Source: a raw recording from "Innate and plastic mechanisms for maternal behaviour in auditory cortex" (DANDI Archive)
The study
The authors imaged calcium in excitatory or inhibitory neurons of the auditory cortex of female mice while playing pure tones, recorded pup distress calls, and calls morphed to be faster or slower. They ask how much of the cortex's sensitivity to pup calls is innate, and how experience with pups and oxytocin shape it.

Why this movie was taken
It is a baseline tone session in a pup-naive virgin female (C57BL/6), before co-housing with a mother and litter. Pure tones in half-octave steps were played; sound times are not stored. In vivo two-photon imaging of a calcium indicator (type not recorded) in inhibitory neurons; a cell brightens as calcium rises with firing. One grey panel, with no correction for motion or bleaching. The clip covers 0 to 58.62 s (230 frames, about 0.26 s apart), an excerpt of a 1450-frame recording. Each frame is a running mean of 5 raw frames (1.3 s), lightly smoothed, which blurs fast changes; contrast is fixed. Fine flickering grain is photon noise. Scale not recorded; the picture may be rotated or mirrored.

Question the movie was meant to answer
Does the brightness of individual inhibitory neurons change during the tone session, and if so in which cells, when and for how long?

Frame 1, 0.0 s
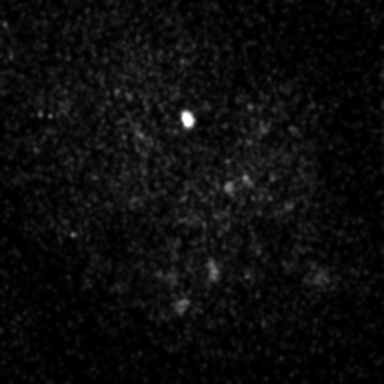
The labelled cells are inhibitory neurons of the auditory cortex, a GABA-releasing minority scattered among unlabelled excitatory cells, which fits the few, widely spaced somata here. In other work, tones reach the cortex through the thalamus and drive excitatory and inhibitory cells together. Inhibition then follows excitation within milliseconds, limiting how long and to which frequencies the excitatory cells fire. When an inhibitory neuron spikes, calcium enters through voltage-gated channels and binds the indicator, so its soma brightens quickly and dims over roughly a second as calcium is cleared. This session probes which cells respond to pure tones before the female has met pups.

At the start, most of the population is probably near resting calcium: a neighbouring pair near the centre, two somata further from the bright cell and a diffuse, probably out-of-focus one barely rise above the dim neuropil. One compact cell far outshines them. It may be firing strongly, express more indicator, or be an unhealthy, calcium-loaded cell; a single frame cannot separate these, and only a later decline would favour activity. Its signal appears clipped at this contrast, so modest changes in it could be missed. No response to sound can be judged yet.

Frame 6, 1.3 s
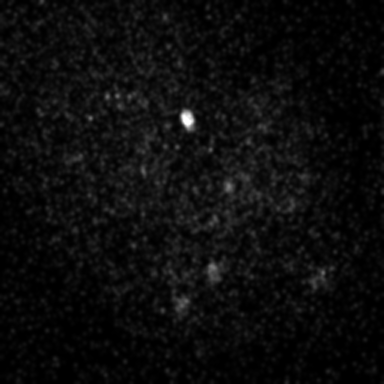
No inhibitory neuron shows a clear rise in calcium over this interval, so there is no sign yet of a tone recruiting these cells, although weak or brief firing could be lost in the noise and the 1.3 s averaging.

The one candidate change is a decline: the smaller, fainter member of the central pair fades stepwise into the neuropil while its neighbour stays visible. This could be calcium being pumped out and buffered after earlier spikes, since the pace fits. However, the cell was barely above background, so photon noise or a slight shift in focus could explain it equally well.

The brightest cell remains far above all the others, and its lower end looks softer and slightly extended. That suggests small tissue movement rather than a clear fall in calcium, and its persistence does not distinguish sustained firing from high indicator expression or poor health. The two distant somata and the diffuse cell hold roughly steady, consistent with little change in their firing.

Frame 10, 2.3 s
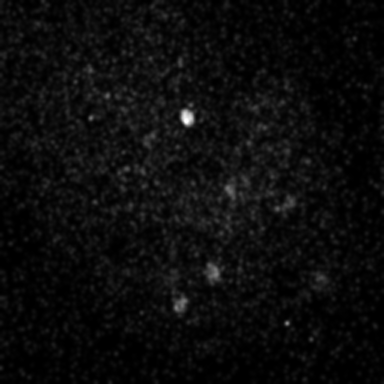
No inhibitory neuron produces a secure calcium rise in this second, so there is still no convincing sign of a tone driving these cells together. A faint patch beyond the central pair gradually becomes slightly more distinct from the neuropil and stays so. That could be a weakly active soma or process accumulating a little calcium, but it was already faintly present and barely clears the photon noise.

The two distant somata also gain roughly a quarter in signal, the nearer one peaking near 2.0 s, which modest firing could explain. However, the diffuse cell loses about a third over the same second, and the brightest cell loses its soft lower extension early and much of its clipped core by the end. Opposite changes in neighbouring cells within one second fit a small shift in tissue depth better than a shared calcium event. A small calcium decline in the brightest cell remains possible, and it still lies far above the others.

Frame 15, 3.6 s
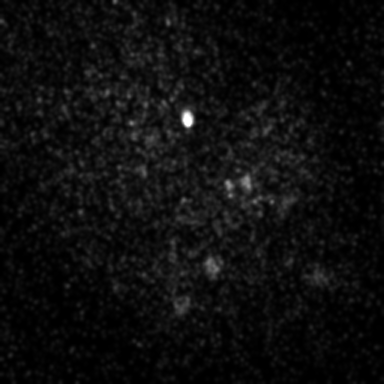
The inhibitory network begins its first shared calcium rise. The fainter member of the central pair, sunk in the neuropil until about 2.6 s, becomes visible near 2.8 s and strengthens in each later frame until it exceeds its neighbour, a gain of about fourfold. Over the same second the neuropil, probably fine processes of the labelled cells and out-of-focus signal, brightens by nearly a fifth across the tissue. A burst of spikes letting calcium into this cell, together with input reaching many processes at once, would fit, with the 1.3 s average stretching a fast onset into a ramp. A tone or a spontaneous network event could provide that input.

Tissue movement is a rival for the single cell, though less so for a field-wide rise. The nearer of the two distant somata and the diffuse cell shift slightly, while the brightest cell becomes narrower and regains its clipped core. The other distant soma dims slightly and looks ring-like, probably because the focal plane now crosses its indicator-poor nucleus, so its fading need not mean less firing. The central cell's partner gains only modestly, so strong somatic recruitment is selective even though the surround rises broadly.

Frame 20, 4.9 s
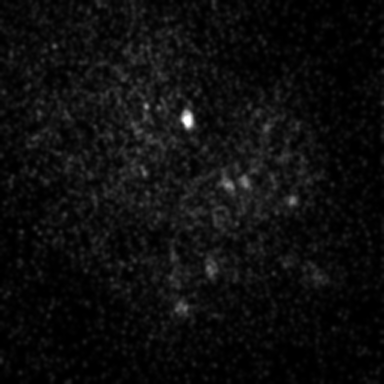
The shared calcium rise crests and begins to clear. The neuropil peaks at about 4.1 s, some quarter above its level at 2.3 s, and the brightened central cell peaks at the same moment, holds until about 4.4 s, then loses roughly 40% by 4.9 s. A common rise and fall fits one brief volley of input to this cell and to many fine processes, followed by calcium clearance; a tone could have caused it, but one event cannot show that.

A small, compact structure beyond the central pair, on the side away from the brightest cell, gathers from about 4.1 s into a distinct spot by 4.6 s and remains at 4.9 s. An inhibitory soma or process may have begun firing, but the sharpening also fits tissue moving into focus.

The focal plane is probably changing too. The central cell's partner persists and elongates, a faint ring, probably a soma cut through its nucleus, emerges as the nearer distant soma fades and narrows, and the farther one loses its ring and becomes compact. These mixed shape changes make the single-cell signals less secure than the field-wide pulse. The two distant somata show no matching rise, so recruitment of cell bodies stays selective.

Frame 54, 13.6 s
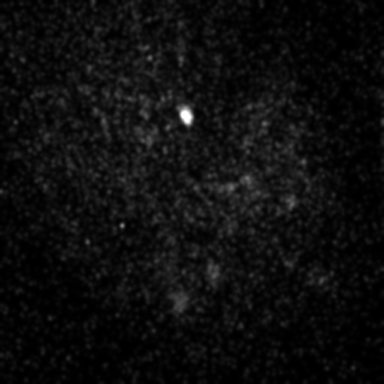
The inhibitory network produces a second, smaller shared rise and then loses signal in the central pair. The neuropil settles by about 7 s, climbs to a crest near 9.5 s, about 5.4 s after the first, and falls by 11 s. Both central somata are compact and distinct at 8.7 to 9.2 s, and the farther distant soma climbs from about 7 s to a modest peak near 10.2 s, roughly 70% above its earlier level. Shared input to these cells would fit, although the neuropil gain is only about 15%.

The central pair then loses contrast and nearly merges with the neuropil by 11.3 to 11.8 s. Calcium clearance could produce this pace. However, the brightest cell also dims, elongates and loses its clipped core at 11.3 to 11.8 s before regaining it, so a shared shift in focal plane probably explains part of the loss. The pair recovers only partly and is diffuse at 13.6 s.

The spot beyond the pair is lost by about 6 s and returns faintly as a broader patch from 11.8 s, which makes a structure drifting through focus more likely than a burst. The farther soma ends softer and dimmer, while the neuropil is beginning to rise again at 13.6 s.

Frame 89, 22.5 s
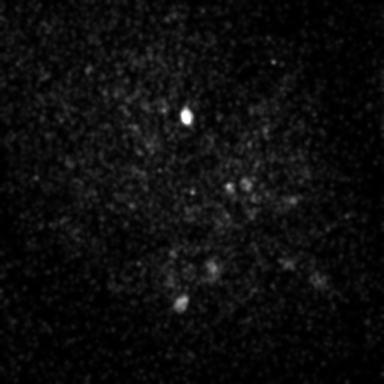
The inhibitory network settles into a repeating pulse that is probably driven by the tones. The neuropil crests at about 14.3 s and again at 19.5 s, the latter about 40% above its trough, continuing crests at 4.1 and 9.5 s: a spacing near 5.1 s. Other tone recordings, from this mouse and from another mouse, pulse on the same spacing and frame schedule, whereas this mouse's pup-call recording does not. Spontaneous events would not keep such a timetable, so regular sound presentation is the likely cause, although the sound times are not stored.

The 19.5 s pulse recruits several somata. The larger member of the central pair, the one that brightened near 4 s, climbs from 18.2 s to a plateau at 19.5 to 21.0 s, then fades and looks ring-like by 22.5 s. Its partner starts from about 19 s and crests later, near 21.5 s. The nearer distant soma peaks briefly at 19.7 s. The farther one has been brighter since about 15.5 s and climbs further to a peak at 21.0 s. These different durations suggest that each cell adds its own firing to the shared input.

Movement remains a rival for individual cells, since the brightest cell distorts at 18.4 to 18.9 s; it stays clipped, with no readable response.

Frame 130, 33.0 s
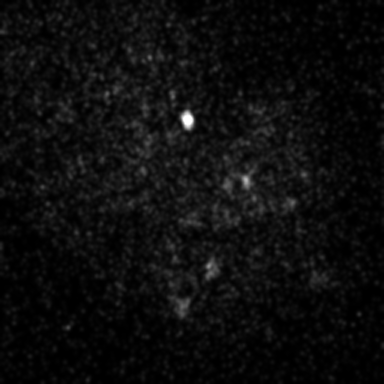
The larger cell of the central pair produces another strong calcium rise. Already raised since a smaller increase at about 26.4 s, it gains signal from 29.7 s, peaks with a bright core at 31.7 s, at more than twice its level near 29 s, and is fading by 33.0 s. A short burst of spikes followed by calcium clearance would fit, with averaging blurring the onset. Its partner is distinct until 30.7 s, then sinks toward the neuropil as the larger cell peaks, so the two do not rise together this time.

The neuropil's rhythm weakens here. It barely rises around 25 to 26 s, then forms a broad crest at about 30.2 to 31.7 s, later than the earlier spacing predicts, with fine threads and a small spot toward the brightest cell. If tones set the pace, these may have been frequencies that drive this patch weakly, but that is a guess. The larger cell again rises alongside its surroundings, which supports shared drive. However, the brightest cell changes shape at about 24.6 s and becomes rounder near 31 s, so focus may contribute. A thin process, probably a dendrite, becomes visible at the larger cell late on. The farther distant soma rises briefly to about 25.6 s, then ends dimmer and less compact than at 22.5 s.

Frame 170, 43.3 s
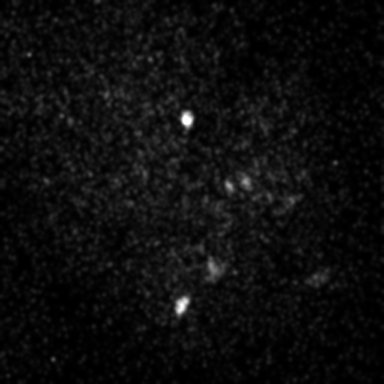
The farther distant soma now gives the most convincing calcium rise so far. It is faint at 38.4 s, strengthens from about 39 s to a first peak near 41.0 s, dips by about a quarter around 42.2 s, and climbs higher to a compact, bright core at 43.3 s. This stepped course suggests repeated bursts, each adding calcium before the last is cleared. Focus alone explains it poorly: the larger central cell shows its thin dendrite at 41.0 to 41.5 s much as at 33.0 s, when the farther soma was dim at a probably similar plane. Movement may still add to the gain.

The probable tone-driven pulse is regular again, with neuropil crests at 35.1 and 40.2 s. At the first, both central cells are bright together and the farther soma follows with a brief peak near 35.8 s. At the second, the partner brightens with the surround while the larger cell stays low until about 41.5 s, and the farther soma's long rise begins. Recruitment therefore differs from pulse to pulse, as it could if successive tones differ in frequency.

The nearer distant soma stays brighter from about 34 s than at 33.0 s, though its changing shape leaves focus as a rival. The small spot toward the brightest cell, probably a process, brightens about fourfold to 37.1 s and fades by 40 s, off the pulse.

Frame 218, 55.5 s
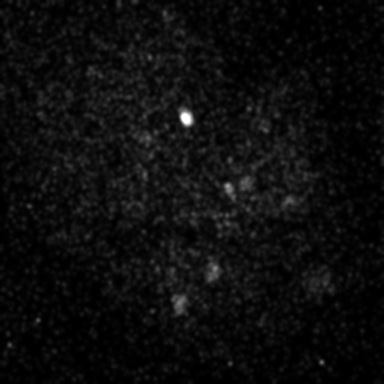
The farther distant soma completes its long calcium rise in bursts and then clears it. It peaks at about 43.5 s, dips near 44.8 s, peaks again at about 46.1 s, declines in steps to about 50 s and reaches its earlier low level by 53 s. Firing probably came as repeated bursts and then slowed enough for pumps and buffers to catch up.

The probable tone-driven pulse continues, with neuropil crests at 45.1 and 50.2 s, a small extra rise near 48 s and a weak one near 55.3 s. At 45.1 s the nearer distant soma gives a brief peak, while the larger central cell has already crested at about 44.3 s. At 50.2 s the larger cell gives its strongest response: it rises from 49.1 s, nearly triples by 50.4 s and is back near its starting level by about 52 s. Its partner and the nearer soma rise less at the same moment, and the spot beyond the pair follows near 50.9 s. Several cells joining one pulse strengthens the case for shared, probably tone-evoked input, with the larger cell most responsive to that one.

Movement still limits the later changes. The brightest cell elongates and loses its clipped core between about 51.5 and 53 s, and by 55.0 s the partner is compact while the larger cell is diffuse and the farther soma broadens, so their final fading may be partly a focus change.

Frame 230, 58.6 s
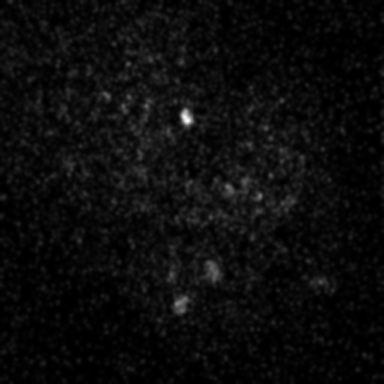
The inhibitory population ends the clip without a shared calcium rise, and the neuropil sinks slowly after a weak crest near 55.3 s. The main change is a fall in the brightest cell, which stays clipped until about 57.3 s, begins to lose its core at 57.6 s and is clearly dimmer and internally uneven by 57.9 to 58.6 s. Calcium clearance after firing could do this, but a shift in focus fits better. It lost its core in the same way, with a change of outline, near 11.5 and 52 s. Small puncta, probably processes or boutons cut across, sharpen beyond it at 57.6 to 58.1 s, while the nearer distant soma becomes arc-like and the diffuse cell narrows.

The faintly hollow centre at 57.9 to 58.1 s may be an indicator-poor nucleus. If so, it would weakly favour high expression over the calcium-loaded, unhealthy state considered earlier.

The compact member of the central pair is strongest around 56.1 to 57.1 s, then loses nearly half its signal together with the brightest cell, so its decline is equally insecure. The farther distant soma rises briefly and modestly at about 56.3 s, then returns to its lower level, with no sign of renewed sustained firing.

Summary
Inhibitory neurons of the auditory cortex release GABA, which limits when and how strongly excitatory cells fire. Their spikes admit calcium, which brightens the indicator until pumps and buffers clear it. Here, a shared neuropil pulse recurs about every 5.1 s, with clear crests near 4.1, 9.5, 14.3, 19.5, 30.7, 35.1, 40.2, 45.1 and 50.2 s and weak rises near 26 and 55 s. Another tone recording of this mouse and one of another mouse pulse on the same frame schedule, but this mouse's pup-call recording does not, so the pulses are probably evoked by the tones. Individual cell bodies join selectively. The larger central cell responds most strongly near 4, 19.5–21, 31.7 and 50.4 s; its partner gains less but follows the pulse more often. The farther distant soma rises at about 15.5–22 s, peaking at 21.0 s, and most strongly at 39–50 s, with peaks near 41.0, 43.5 and 46.1 s. The brightest cell is mostly clipped; its losses of core signal near 11.5, 52 and 58 s are probably focus shifts.

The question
Largely yes: brightness changes in individual inhibitory neurons during the tone session. The farther soma's 39–50 s rise is the most secure, reaching about three times its earlier level. The larger central cell rises for one to a few seconds at several pulses, and its partner shows smaller rises in about seven of eleven cycles. The nearer distant soma peaks briefly at 19.7 and 45.1 s with the neuropil and is raised between about 34 and 46 s, but its changing shape leaves focus as a rival. The diffuse cell and the spot beyond the pair are not separable from movement, and clipping hides modest changes in the brightest cell. The 5.1 s timetable ties the shared pulse to sound presentation indirectly; without sound times, no response can be assigned to a particular tone. Averaging blurs onsets and durations.

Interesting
1. The neuropil pulse varies from strong to almost absent on a fixed timetable. Tones of different frequency driving this patch unequally would explain that. I am fairly confident of the rhythm and of its link to sound presentation, less so of frequency tuning. Sounds can also evoke small, stereotyped body movements with their own neural signature [PMC9905016], so tone times should be combined with video, running and pupil records.

2. The farther distant soma's long, multi-peaked rise outlasts any single pulse, and its peaks come about 2.5 s apart, so they are not simply one per pulse. Its two main climbs continue after the pulses at 19.5 and 40.2 s. Locomotion, arousal or lasting local activity could sustain such firing. I am fairly confident of the rise, but not of its cause. Motion-corrected traces of the full recording with behaviour would test it.

3. The central pair does not reliably alternate: their traces are weakly and positively related, within chance. They brighten together near 4, 35 and 50 s but diverge near 26 and 31.7 s. Different tone preferences on top of shared input could explain this, with slightly different depths as a rival. Tuning curves and a volume scan could separate these.

